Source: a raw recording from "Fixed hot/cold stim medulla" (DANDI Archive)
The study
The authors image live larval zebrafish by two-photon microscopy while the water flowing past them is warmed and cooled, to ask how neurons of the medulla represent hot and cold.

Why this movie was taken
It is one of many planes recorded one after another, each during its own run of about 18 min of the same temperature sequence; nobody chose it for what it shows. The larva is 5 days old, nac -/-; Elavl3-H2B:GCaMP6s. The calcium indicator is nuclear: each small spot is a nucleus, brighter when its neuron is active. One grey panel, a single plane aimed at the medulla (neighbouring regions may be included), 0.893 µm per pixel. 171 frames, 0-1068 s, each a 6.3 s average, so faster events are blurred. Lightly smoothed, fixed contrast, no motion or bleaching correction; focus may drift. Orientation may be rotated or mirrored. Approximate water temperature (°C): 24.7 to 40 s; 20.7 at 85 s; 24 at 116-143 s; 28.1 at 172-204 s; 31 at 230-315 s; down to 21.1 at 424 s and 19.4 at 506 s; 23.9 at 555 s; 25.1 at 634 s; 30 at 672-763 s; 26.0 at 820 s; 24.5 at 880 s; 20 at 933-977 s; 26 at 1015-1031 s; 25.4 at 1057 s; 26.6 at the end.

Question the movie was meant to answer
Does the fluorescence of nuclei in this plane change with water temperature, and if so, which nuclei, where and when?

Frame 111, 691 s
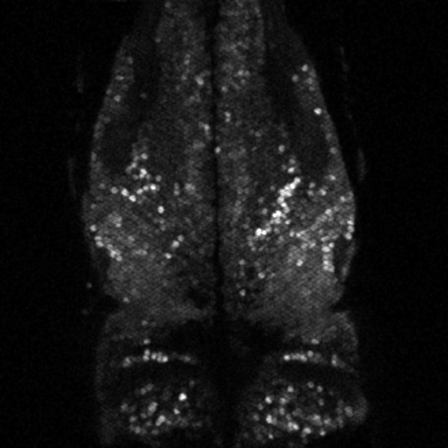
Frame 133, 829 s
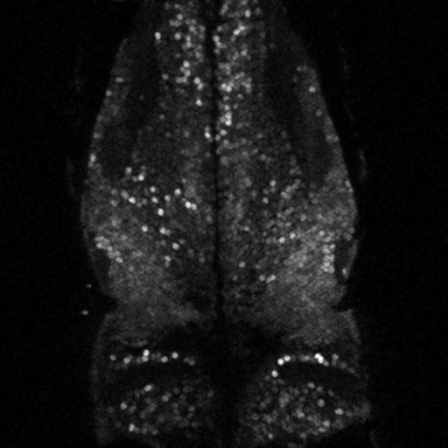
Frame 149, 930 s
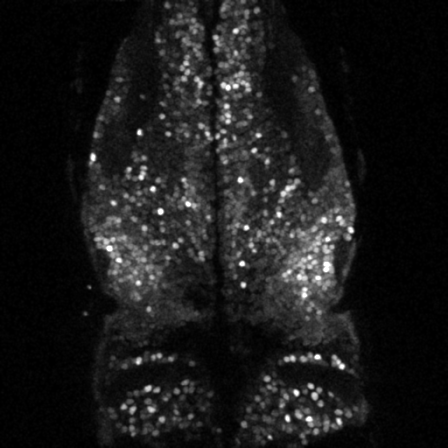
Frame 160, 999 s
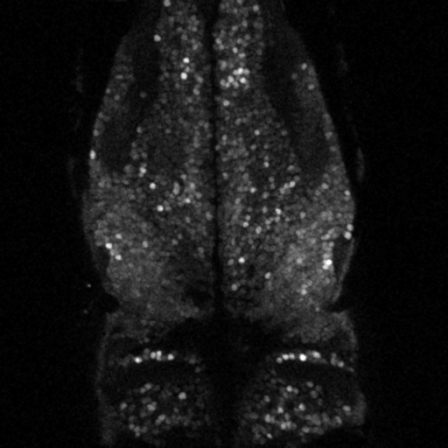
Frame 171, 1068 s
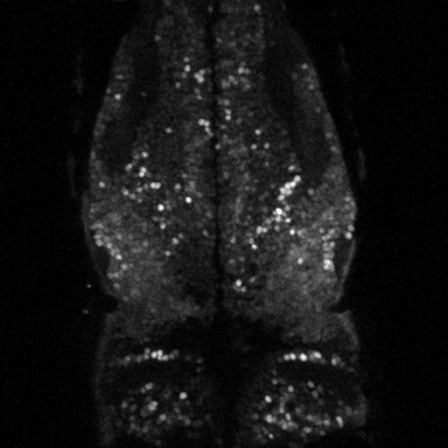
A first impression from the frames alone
Push-pull between caudal medulla and lateral cerebellum at constant cold. With the water steady near 20 °C and medial nuclei holding position, the lateral cerebellum dims as caudal neurons brighten (936-955 s) and then recovers as caudal neurons fade (967 s). Cerebellar dips also accompany other caudal flares in the cold. Inference: granule cells carrying a tonic cold-related signal may be inhibited during motor drive, for example by Golgi cells or reduced mossy input, gating sensory signals during action. This is cleaner than earlier bursts, where depth changed with them.

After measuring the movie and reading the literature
Cold-active lateral hindbrain cells dim during caudal bursts
In one larval fish, when nerve cells at the back of the hindbrain flare together, perhaps as the fish tries to swim, groups of cold-excited cells on both sides near the cerebellum usually dim by about a tenth, most clearly in cool water.

No tail record, axial correction, cell marker or inhibition block exists for this movie, so what drives the caudal flares, which cells dim and how they are turned down are untested. What can be tested is whether the dimming is real.

It is. In water near 20 °C, paired lateral patches just behind the midbrain-hindbrain border fall by roughly 10-20% over frames 151-153 while caudal medullary nuclei roughly double, and recover by frames 154-155. Two-thirds of 65 lateral nuclei dim and few brighten. The timing is looser than "push-pull": recovery comes while the caudal cells are still bright, and right-patch texture shifts slightly within the episode, so it is not the cleanest example.

The whole movie is stronger evidence. Across 28 large caudal flares the left patch falls in 27 and the right in 25; across 42 that include small flares, in 33 and 35. Dips average 14% in cold, 10% at intermediate temperature and 6% in warm water, where only 3 of 6 exceed 5%. An arc of midbrain nuclei and a medullary chain fall too.

The main worry is that flares are swim attempts that move tissue within each 6.3 s average. Burst frames are hazier, lateral sharpness drops and bursts with more texture change dip more. Yet flares with little in-plane jump still dip, 12 of 12 here and 13 of 14 in plane 6, whereas jumps without a flare do not dip (5 of 23; 3 of 12). Displacement, blur and plane-difference maps explain only a fifth to a quarter of the dip pattern. A brief, purely axial push remains possible.

Brighter cells dip more. That looks like suppression of a cold signal, but once brightness is removed the link to cold response is modest (r about -0.3). A cold-specific gate is therefore unsupported, and granule or Golgi cells are guesses; lost input would do as well as inhibition.

The effect is seen in three planes of one fish. Fish 76 is equivocal and fish 91, at another depth, shows the opposite sign.

No source paper was found. Nearest is PMC6134141, where cerebellar cells fall silent during visual motion; PMC10667368 shows swim-locked tectal inhibition. New here is only the coupling of such suppression to caudal flares in cold-excited lateral cells: a known kind of effect, worth a tail-tracked and paralysed-fish test.

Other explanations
1. Movement artefact (axial displacement or blur within each 15-frame, 6.3 s average), about 0.2 as main cause. For: shifts co-vary with flares (r -0.40 y, -0.34 x); burst frames look hazier; lateral sharpness falls (r -0.59) and so does the tissue edge (-0.60); bursts with more texture change dip more (-9% vs -5%, though their caudal flares are larger); a blur map resembles the dip (r 0.48/0.41). Against: still flares dip 12/12, jumps without a flare do not dip, one-sided dimming, unchanged rostral block. A brief, purely axial push that returns within the average could escape these tests; plane 6 is a coarse depth reference (median-image r 0.29-0.36).

2. Less excitatory drive (changed flow or heat at the skin, less mossy-fibre input) rather than inhibition: not separable here; if the suppression is real, about as likely as inhibition.

3. Independent alternating arousal rhythm, about 0.07. Against: strongest at lag 0 (-0.57 left), positive by the next frame (+0.36). But the left and right correlations are also negative one frame earlier (-0.30, -0.39), which this rival would allow.

4. Detector or display artefact, about 0.02: saturated pixels 0.05%, background and dark tract flat.

5. Temperature change alone: rejected; the sign of r is the same in cold, intermediate and warm water, though the dip is smaller when warm.

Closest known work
Nearest: PMC6134141 (opened): 5-6 dpf zebrafish hindbrain imaging with tail tracking; a small cluster, mostly in the cerebellum, is suppressed during moving visual stimuli, overlaps gad1b (Purkinje, Golgi, stellate), and is suggested to be constitutively active and silenced in sensorimotor processing. Same: tonic cerebellar activity falling in a sensorimotor epoch. Differs: visual, stimulus-locked, assigned to GABAergic cells; no temperature. Left as new: coupling to spontaneous caudal flares, in a patch excited by cold.

PMC10667368 (opened): swim-locked inhibition of tectal neurons in larval zebrafish, by patch clamp. Same: motor-linked suppression, possibly related to the arc seen here. Differs: visual, sub-second; it notes granule-cell firing rises during swims, opposite in sign.

PMC5701187 (opened): many zebrafish granule cells decrease during optokinetic stimulation. Differs: eye/visual task; motor coding deferred.

PMC3411825 (opened): mouse granule cells increase in locomotion but respond less to stimuli. Same: state-dependent change. Differs: sign, species, modality.

PMC10368569 (opened): zebrafish cerebellum review; no matching result in passages read.

PMC6947483 (search abstract only): motor inhibition of lateral-line hair cells. Knogler 2017 on granule cells seen only as a citation, not read.

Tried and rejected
Unfiltered whole-movie correlation is positive (+0.24) because both regions rise in cold; only fast components are opposed. Depth by similarity to plane 6 was weak. Landmark spots outside the brain were too faint to decide. Caudal nuclear medians were undefined near the image edge and were not used. A selective link to cold was weakened by controlling for brightness. 'At all temperatures' was narrowed: warm dips are small. Patch boxes in other planes were placed by eye; those in plane 16 and fish 91 are not anatomically equivalent.

